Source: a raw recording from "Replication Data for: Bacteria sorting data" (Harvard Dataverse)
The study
Group A Streptococcus is carried by flow through a deterministic lateral displacement (DLD) device, a microfluidic pillar array that sorts particles by effective size. The deposit holds all videos and images of bacteria in this device (device 1 of the paper) and in batch.

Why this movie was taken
It is one of several short clips of passages along pillar rows; others show two outlets and an outlet reservoir. The authors cropped it to about two rows, probably in the section with the first critical diameter. Flow runs left to right. Large fixed circles are pillars; small moving objects are inferred to be bacteria or clusters. The species is non-motile, so movement is passive; whether the bacteria were alive is not recorded. Top: transmitted light, probably brightfield, unstained. Bottom: the same frames, smoothed, with static background and pillar vibration subtracted; mid-grey means no change, dark or bright means optical contrast, and faint pillar outlines are artefacts. 40X according to the file name; all 58 frames of the clip, enlarged 2x from a JPEG-compressed source. Strain, flow rate, scale and frame interval are unknown; no stimulus is recorded.

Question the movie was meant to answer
What path does a bacterium or cluster take relative to the pillar rows, and do its orientation or shape change on the way?

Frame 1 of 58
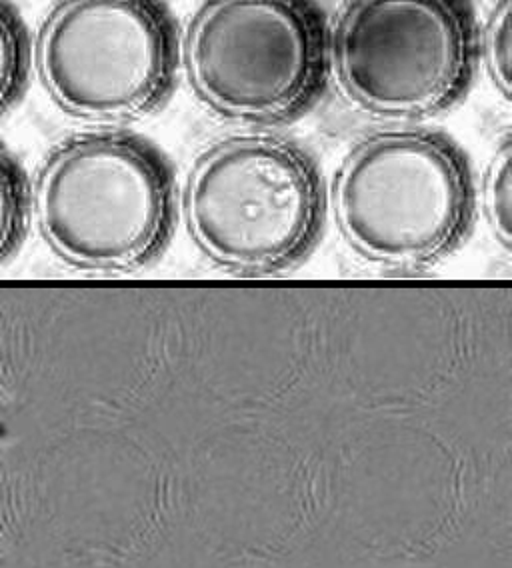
Group A Streptococcus is a non-motile coccus, so any cell or cluster here goes where the fluid carries it. Its cells, known from other work to be just under a micrometre across, divide in roughly parallel planes and often stay joined by incompletely split wall, forming pairs and chains; surface proteins such as M protein can also make them clump. The transported unit may therefore be elongated or irregular, and shear near a pillar can rotate it. In a DLD array, units below the critical size follow the streamlines and periodically zigzag between rows, whereas larger ones are pushed off each pillar and stay in their lane. For a chain, orientation decides whether its width or its length counts, which is what following one passage can test.

At the start, the lane between the two pillar rows is almost empty. A compact dark object with bright flanks is just appearing at its upstream end, probably a bacterium or small cluster arriving with the flow. It is cut off by the edge of view, so chain length, orientation and eventual path cannot yet be judged. The bright-rimmed bodies over the middle lower pillar vanish on background subtraction, so they are stationary: perhaps stuck material or pillar defects, not travelling cells.

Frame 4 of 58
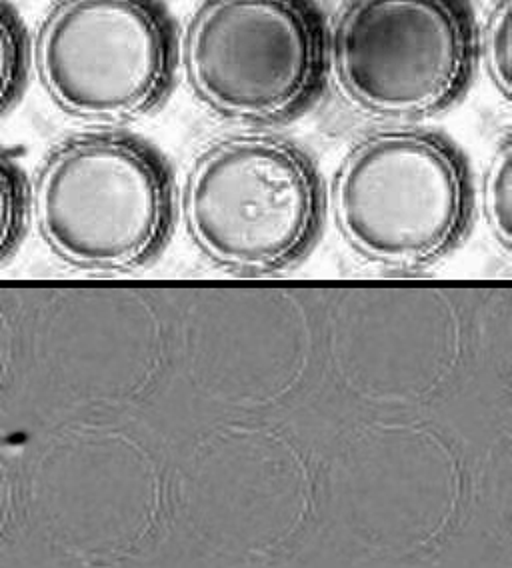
The flow has now carried the unit into the lane, where it shows as an elongated body lying mostly along the stream. This fits a short streptococcal chain better than a single coccus, though individual cells are not resolved and its trailing end is barely clear of the edge of view. It advances by a similar small step in each frame, as expected for a passive particle.

As it leaves the upstream lower pillar, it also sinks slightly toward the lower row. Streamlines probably spread there into the space behind the pillar, so the dip alone is not a zigzag; the test is whether the unit is carried over the next lower pillar or slips between the two.

Its leading end now tips slightly toward the upper row, whereas a frame earlier it lay nearly level. This may be the start of rotation as the flow bends up around the next pillar, but part of the change could simply be more of the body coming into view.

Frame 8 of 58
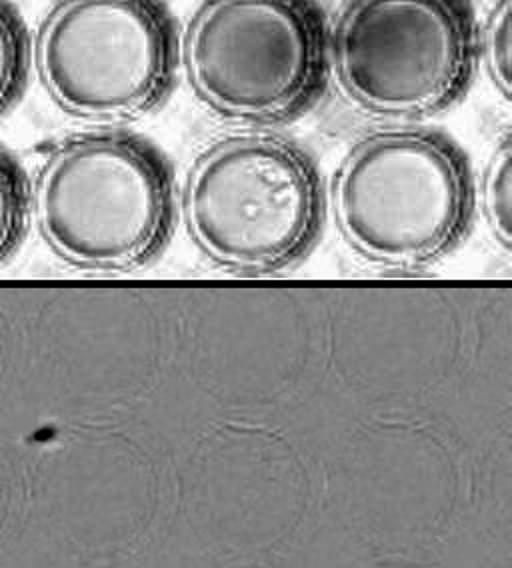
The unit is being carried over the next lower pillar rather than slipping down between the two. Its earlier dip has levelled off and turned into a slow climb, and it now lies at that pillar's upstream shoulder. For this gap at least it stays in its lane, but one gap cannot separate bumping from the lane-keeping part of a zigzag.

The whole body is now in view and its upstream-low, downstream-high tilt persists, so the tilt noted earlier was not just the edge of view. The chain probably turned as streamlines bent around the pillar, then held a fairly steady angle, somewhat steeper than its path. Its steps have also lengthened slightly, which fits fluid speeding up as the passage between pillars narrows.

The trailing end now looks thinner and paler than the leading part. Fewer cells there, or a tail tilted out of focus, could explain this; it does not show that the chain is bending or breaking.

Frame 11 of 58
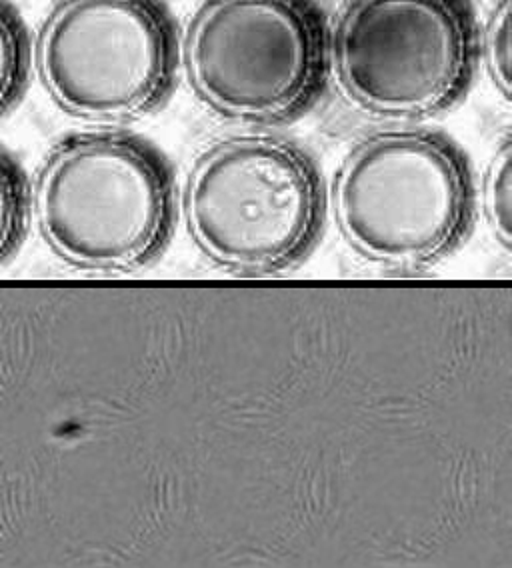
The flow is now squeezing the chain into the gap between the upper and lower pillars, and it speeds up there: its steps lengthen steadily while it climbs along the lower pillar's upstream shoulder, still short of the crest. With no motility and negligible inertia at this scale, that acceleration reports faster fluid in the narrowing passage.

The chain now overlaps the pillar's dark rim, so it travels very close to the wall. That is where a DLD pillar would push an oversized unit outward, but contact cannot be judged through this rim, which probably also explains its weaker contrast.

Its leading end stays tipped up, close to the local path direction, with no clear rotation. Shear from the wall below should eventually tip that end down, so the crest will be informative. The pale tail noted earlier is not consistently visible, so it was probably focus or optical fringing rather than fewer cells.

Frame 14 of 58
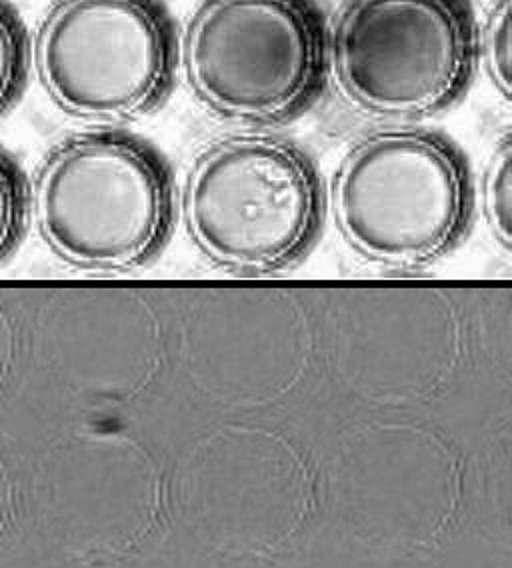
The chain has been carried to the crest of the lower pillar, the narrowest part of the gap, without dropping between pillars. Its climb flattens as it gets there, and its steps stop lengthening and stay roughly even, as expected where the passage no longer narrows.

Its raised leading end has come down over these frames, so the body now lies nearly level and parallel to the wall beneath it. That is the direction wall shear should turn it, but a chain simply following the curving streamline would level out too. A continued downward tip, steeper than the path, would favour shear-driven tumbling. Since the pillar rims blur its outline, the apparent thickening is not evidence of a shape change.

A fainter dark band has appeared beside the upper pillar and travels in step with the chain. It is probably the chain's light bent or reflected at that wall, although a second, out-of-focus cell cannot be excluded; it should fade beyond the gap if optical.

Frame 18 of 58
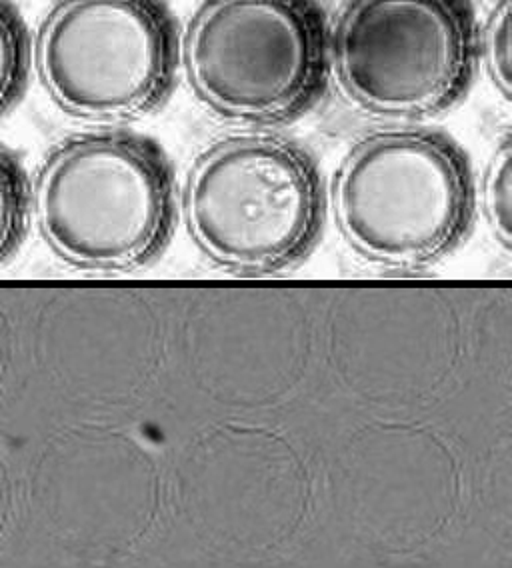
The chain is leaving the gap at the lower pillar's downstream shoulder, where the passage widens and the fluid slows: its steps shorten to about three-fifths of their length at the crest while its path turns gently down. It now faces the opening between two lower pillars, so whether it stays in its lane is again undecided.

Its leading end has kept tipping down, and the body is now clearly steeper than its path, so it is not simply aligning with the streamline. Wall shear probably turns it this way, but the widening flow, which slows along the stream and spreads across it, would add to the tilt. So far this is a partial turn. The more compact outline could be some out-of-plane tilt or just clearer optics away from the rims, not a lost cell.

The companion band faded as the chain left the gap, supporting an optical origin. A second, fainter unit has entered upstream in the same lane, either smaller or out of focus.

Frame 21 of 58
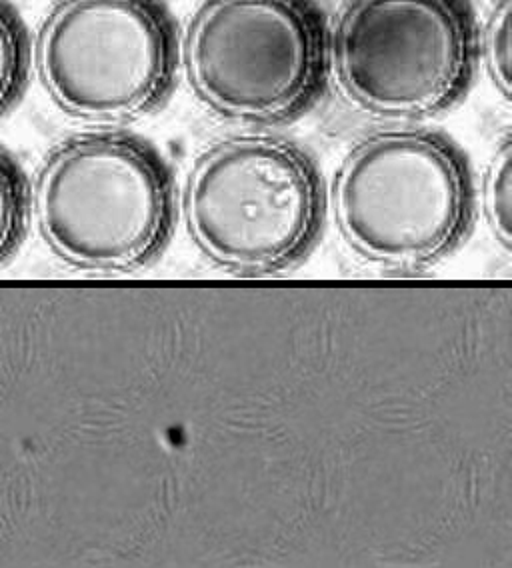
The chain has reached the middle of the opening between the two lower pillars, and its descent has almost stopped while it keeps advancing in even steps. Fluid that feeds a zigzag would be turning down into this opening, so the chain probably remains on lane-following streamlines; reaching the next pillar's shoulder would confirm it.

The body keeps turning in the same sense: its downstream end tips from oblique to steeply down, about 70 degrees from the stream. The turn is too far and too continuous to be alignment with an almost level path, so it looks like the middle of a tumble. Wall shear and flow spreading across the stream would both drive it. The outline is also shorter and broader than on entry, well clear of the rims, so some out-of-plane tilt, folding or a focus change may accompany the turn; a true shape change is not established.

The second unit sits closer to the lower row and moves at about half the chain's present speed, roughly two-thirds of what the chain managed at the equivalent place. Slower fluid there, or near the channel floor or roof, could explain this; the latter would also fit its faintness.

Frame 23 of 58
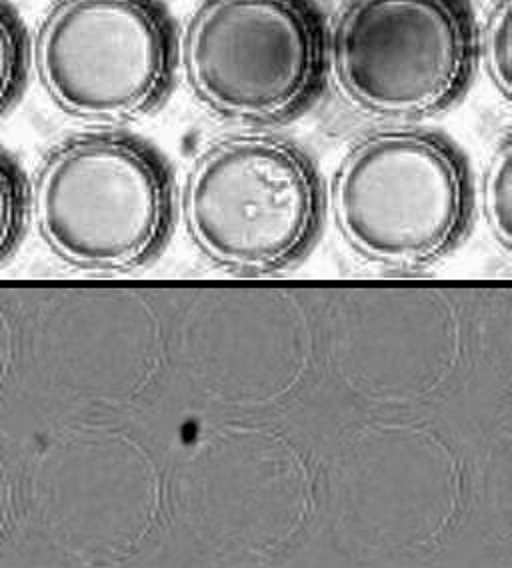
The chain is now turning upward toward the next lower pillar's upstream shoulder instead of entering the opening beside it. Its path has changed from level to a slight climb at nearly even steps, so it has most likely kept its lane through this gap too. Bumping and the lane-keeping part of a zigzag remain indistinguishable.

The body swings past upright: it was steeply downstream-low and now stands across the stream with its upper end slightly ahead. The axis moves in one sense from frame to frame, by no more than about 30 degrees at a time, so this is most simply one continuous forward turn rather than a rocking back. That is what shear near the lower wall does, because faster fluid above pushes the upper end forward. The cells are unresolved and the two ends look alike, so end identity rests on that continuity. The body remains dark and broad, so some out-of-plane tilt or folding is still possible.

The second unit begins climbing toward its own pillar's shoulder. It almost vanishes for one frame, probably while passing through focus, so its speed over this interval is unreliable.

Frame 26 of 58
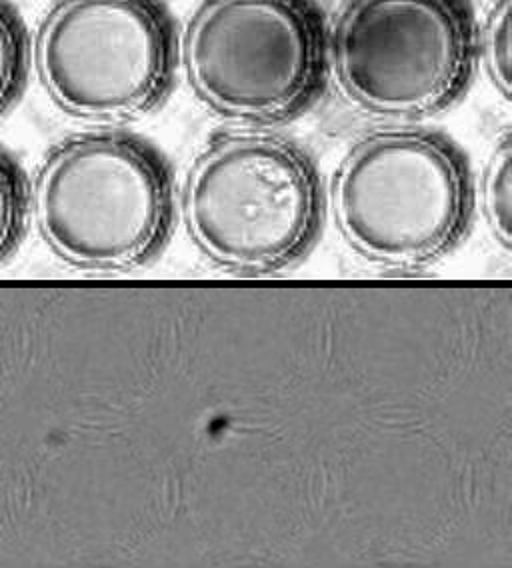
The chain has reached the next lower pillar's upstream shoulder, so it has kept its lane through this second gap as well. Its steps lengthen from frame to frame as it climbs into the narrowing passage, repeating the speed-up at the previous pillar.

The body keeps turning in the same sense: its upper end leads more each frame, taking it from nearly upright to an oblique, downstream-high tilt. This continuous swing strengthens the case for tumbling driven by shear near the wall, although the accelerating flow would also stretch and align it with the stream. It is still roughly 20 degrees steeper than at the previous shoulder, so it is most of the way through a half-turn but has not completed one in one pillar spacing. It still looks shorter than before, and the rim now blurs its outline.

The second unit began level with the chain relative to its own pillar, yet covers only about half the distance. It also lies closer to the lower row, so slower fluid near the pillar wall, or near the floor or roof, seems likely.

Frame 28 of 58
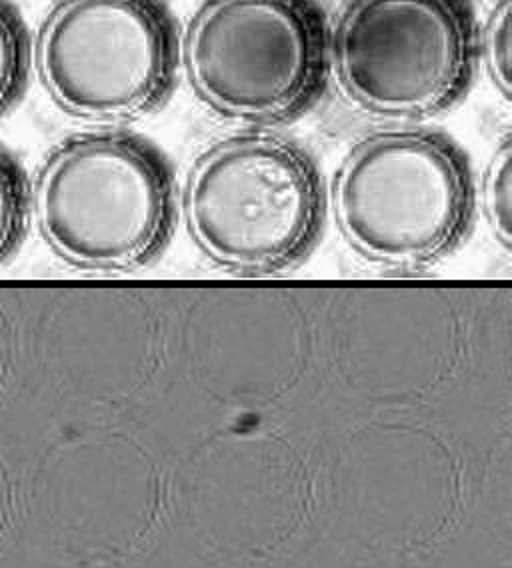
The chain has been carried up to the crest of this second lower pillar, entering the narrowest part of the gap with its lane kept. Its climb is nearly over while its steps still lengthen slightly, as expected while the passage is finishing its narrowing.

Its upper end swings forward only a little further, so the oblique body is slightly shallower, and it looks longer again. That argues against any lasting compaction and favours the earlier short outline being out-of-plane tilt or an optical effect, although the rim blurs the edges here. Wall shear and stretching in the accelerating flow would both turn it this way. It remains more tilted than at the first crest, so its rotation probably does not repeat exactly at each pillar. The pale split along the body overlaps the rim and is not evidence of separating cells.

The fainter unit is now where the chain was two frames ago relative to its own pillar, yet it lies closer to the wall and takes only about three-fifths of the step. That like-for-like comparison supports slower near-wall fluid, although depth may contribute.

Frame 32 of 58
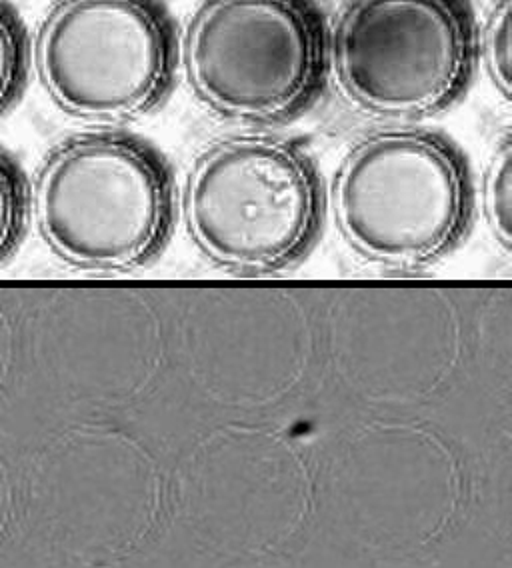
The chain has crossed the second crest and is leaving the gap at the lower pillar's downstream shoulder, where the passage widens and the fluid slows. Its steps shorten steadily to a little over half their length at the crest, and its path bends slightly down, much as after the first pillar. It now faces the next opening, so whether it keeps its lane there is undecided.

Over the crest the forward swing brings the body down to about 20 degrees downstream-high, the tilt it had when approaching the first pillar. Followed through upright, that is one half-turn, the best evidence yet for a shear-driven tumble. The swing then stalls: the downstream end stays raised while the path turns down, whereas at the first pillar's shoulder that end had already tipped down. Probably the chain was still raised when it entered the widening flow, whose sideways spread would hold that end up against wall shear. Rotation therefore does not keep to a regular half-turn per pillar and may depend on the angle at entry. The chain again looks darker and more compact, perhaps from clearer optics beyond the rims or some out-of-plane tilt.

The fainter unit is lost among pillar artefacts as it passes its own crest, so its speed there cannot be compared.

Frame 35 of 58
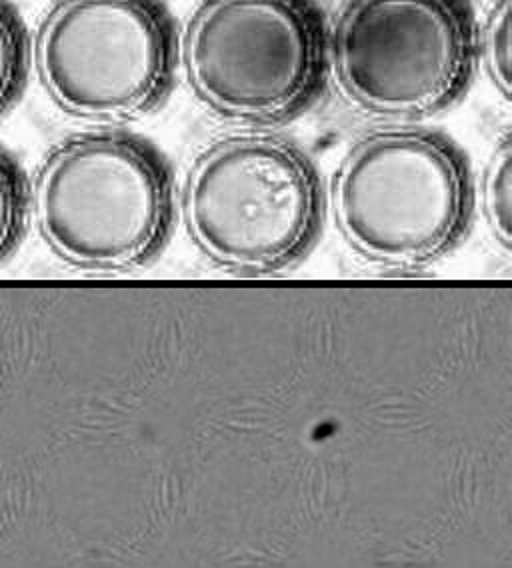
The chain has drifted into the middle of the opening between the second and third lower pillars. Its steps have stopped shortening and are now nearly even, as expected in the widest, slowest fluid. It sinks only slightly and does not turn into the opening, so a third lane-keeping passage looks likely, though only the next pillar's shoulder can confirm it.

Instead of resuming its forward swing, the body tilts back a little, its downstream end now slightly higher. Wall shear would turn it the other way, so this supports the idea that widening flow, compressing along the stream and stretching across it, controls the angle here. Unlike in the previous opening, the chain stays visibly elongated and does not swing through upright.

The fainter unit reappears beyond its pillar's downstream shoulder, so it too has been carried over. It now steps slightly further than the chain, because it has only just left the fast gap, so comparisons of their speeds must allow for position.

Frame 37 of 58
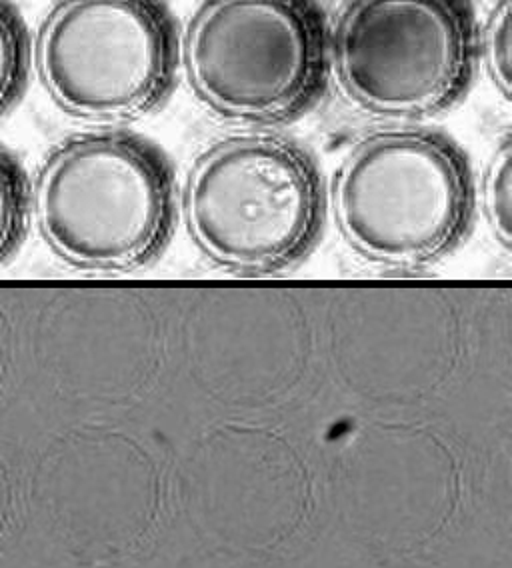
The chain is now being carried toward the third lower pillar's upstream shoulder instead of down into the opening. Its sinking has ended, its path is nearly level, and its leading end already lies above the shoulder, so a third lane-keeping passage is very likely. Its steps are only marginally longer than in mid-opening, so the fluid has barely begun to speed up.

The backward tilt continues slightly: the downstream end stands a little higher and the body remains clearly elongated, with no sign of bending or breaking. Upward-curving streamlines ahead of the pillar probably help hold that end up against wall shear. The chain thus enters this gap already oblique, without the compact, near-upright stage seen before the second pillar.

The fainter unit sinks toward the opening behind the first lower pillar, moving slightly slower than the chain. It now looks faintly elongated, downstream end low, so it may be a pair or short chain rather than a single coccus, although its contrast is close to background. Its lane is undecided.

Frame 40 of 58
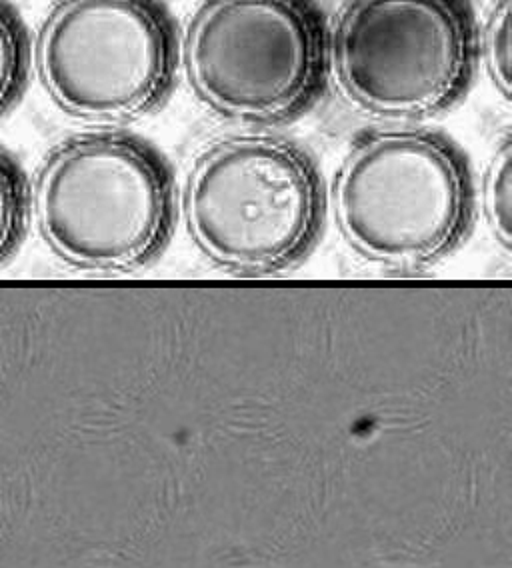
The chain has now been carried onto the third lower pillar's upstream shoulder, so it has passed a third opening without dropping between rows. It climbs gently and its steps lengthen only slightly, so the stronger acceleration of the narrowing gap still lies ahead. Three lane-keeping passages fit bumping but say little against a zigzag. The rows here rise only about one degree from the field's edge; if the flow runs along that edge, a zigzagging unit would change rows only once in some fifty-odd pillars, as in a related array tilted 0.83 degrees with a repeat of 60 (PMC13118485).

Its backward tilt has ended. The downstream end stays raised, but the body is a little shallower and shorter than before, so forward rotation is probably resuming as accelerating flow and wall shear act together. The pillar rim now blurs its outline, so the shortening is weak evidence for out-of-plane tilt or a shape change.

The fainter unit has stopped sinking and begun to rise toward the second lower pillar, so it too will probably keep its lane. It changes from a downstream-low streak to a darker, nearly upright spot, in the same place and sense as the chain's turn. That fits a tumble near the lower wall, though a focus change could contribute at this contrast.

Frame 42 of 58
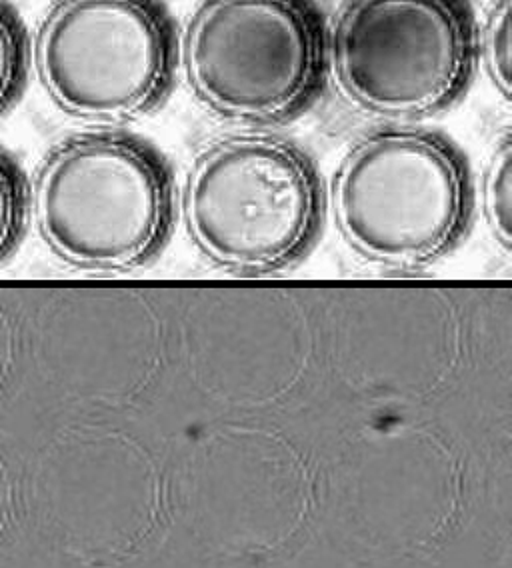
The narrowing gap now takes hold of the chain: its steps lengthen as it climbs gently toward the third lower pillar's crest, still slightly short of it. The accelerating fluid repeats the pattern of the two earlier gaps, and the chain remains in its lane.

Forward rotation has resumed, as suspected. The raised downstream end comes down and the body looks longer and shallower than at the shoulder, consistent with wall shear and stretching flow both turning it toward the stream. The recovered length argues against a lasting shape change, although the rim leaves its outline ragged. The companion band returns beside the upper pillar only as the chain enters this gap, further supporting an optical origin over a second cell.

The fainter unit has climbed to the second lower pillar's upstream shoulder, so it too has very likely cleared this opening. It takes roughly half the chain's step, but it is still in wider, slower fluid, so this is not a like-for-like comparison. It stays compact and dark, leaving its orientation uncertain.

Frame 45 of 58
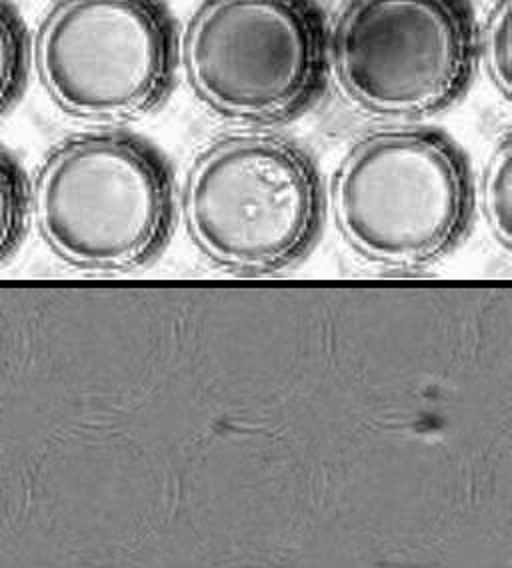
The chain has crossed the third lower pillar's crest and is moving onto the downstream shoulder, still in its lane. Its steps have stopped lengthening and are now marginally shorter, while its path has flattened and barely begun to turn down. That places it just beyond the fastest fluid, before the marked slowing seen after the earlier pillars.

The raised downstream end has come down further, leaving the body nearly level, as it was at the first crest. In between it tipped down, swung through upright and settled back, so this closes a half-turn that took two pillar spacings, with a long pause after the second pillar. Wall shear and alignment with the flattening streamline would both drive the last part. The chain is flatter than at the second crest, again suggesting that rotation depends on the angle at entry. Its ragged outline overlaps the rim and gives no sign of breakage.

The companion band has sharpened into a spot but still keeps pace with the chain, as light redirected at the upper wall would.

The fainter unit climbs the second lower pillar's shoulder with lengthening steps, confirming that it too kept its lane; the streak ahead of it is a pillar artefact.

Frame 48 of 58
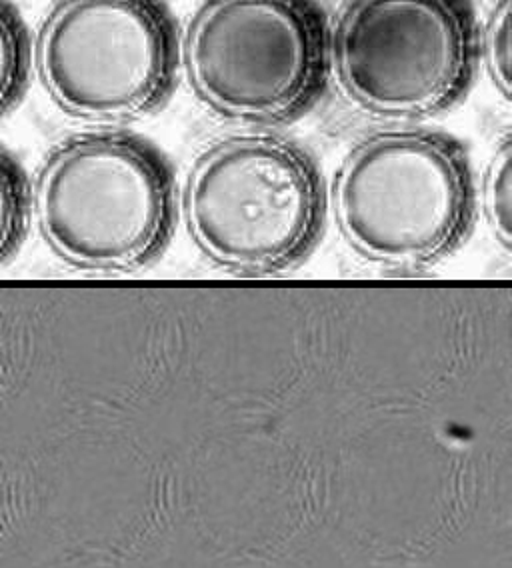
The chain is leaving its third gap at the lower pillar's downstream shoulder, where the widening passage slows the fluid. Its steps shorten to roughly two-thirds of their length and its path turns down, as after both earlier pillars. It now faces the next opening, so its lane there is undecided.

Its leading end tips from nearly level to clearly downward, as after the first pillar and unlike the second, where the chain left the crest still raised. That supports orientation at the crest deciding how the widening flow turns it. The tilt roughly matches the descending path, so streamline alignment could explain it without a tumble. Clear of the rim, the chain is again darker and distinctly elongated, with no sign of breakage.

The companion band fades and disappears, again favouring an optical origin.

The fainter unit has crossed the second lower pillar's crest and briefly outpaces the chain. This supports speed depending strongly on position in the gap and weakens the case for a persistently slower near-wall unit, although artefacts blur its intermediate steps.

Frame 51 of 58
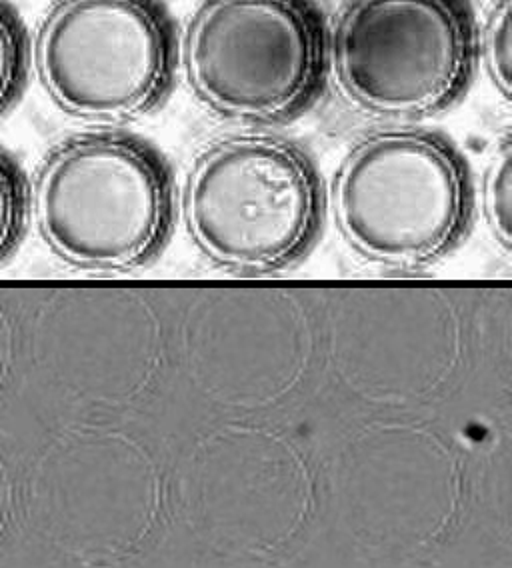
The chain has drifted into the middle of the fourth opening, and its descent has stopped instead of turning down between the pillars. A fourth lane-keeping passage therefore looks likely, but the next pillar's shoulder must confirm it.

The chain slows more here than in any earlier opening: its steps fall to about half of what they were on leaving the pillar, and are shorter than in the two previous openings. Allowing for the tilt of the rows, it has also sunk slightly deeper toward the lower row, by less than a body width, so it is probably in slower fluid nearer the pillars.

The downward-tipped body steepens slightly and then turns shorter and broader, well clear of the rims. It left the first pillar tipped down too, and then swung through upright; it left the second raised and stayed elongated. This fits exit angle deciding whether the widening flow and wall shear carry the chain into a tumble, though so far the turn here is small. Out-of-plane tilt, folding or a focus change could all broaden the outline.

The fainter unit descends from the second pillar's crest at more than twice the chain's present step, again showing that position sets speed. It briefly looks oblique, downstream end raised, before appearing compact, but its contrast is too weak to establish rotation.

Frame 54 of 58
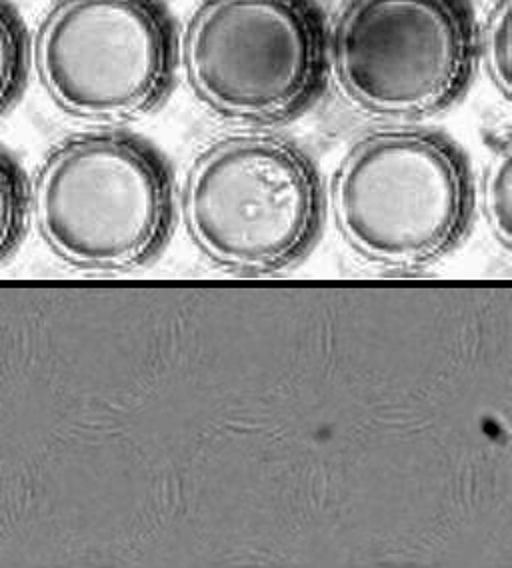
The chain is now being lifted toward the fourth lower pillar's upstream shoulder rather than drawn down beside it. Its path turns from nearly level to a slight climb at small, even steps, so a fourth lane-keeping passage is very likely, although its crossing is still ahead. This excludes only a zigzag that repeats every few pillars; with rows so slightly tilted, a long-period zigzag would look the same here.

The compact stage was brief. The body is readable again one frame later and swings continuously steeper with its lower end still downstream, now clearly oblique. As in the opening after the first pillar, the axis can be followed from frame to frame, so this is real in-plane rotation toward upright in the same sense. Wall shear and the slowing, spreading flow would both drive it. It is slower to steepen than that earlier turn, and upright has not been reached. The paler lower end may be out of focus, not a change in the chain.

The fainter unit enters the opening behind the second lower pillar, its sinking nearly over. It still outpaces the chain slightly; its orientation is unclear.

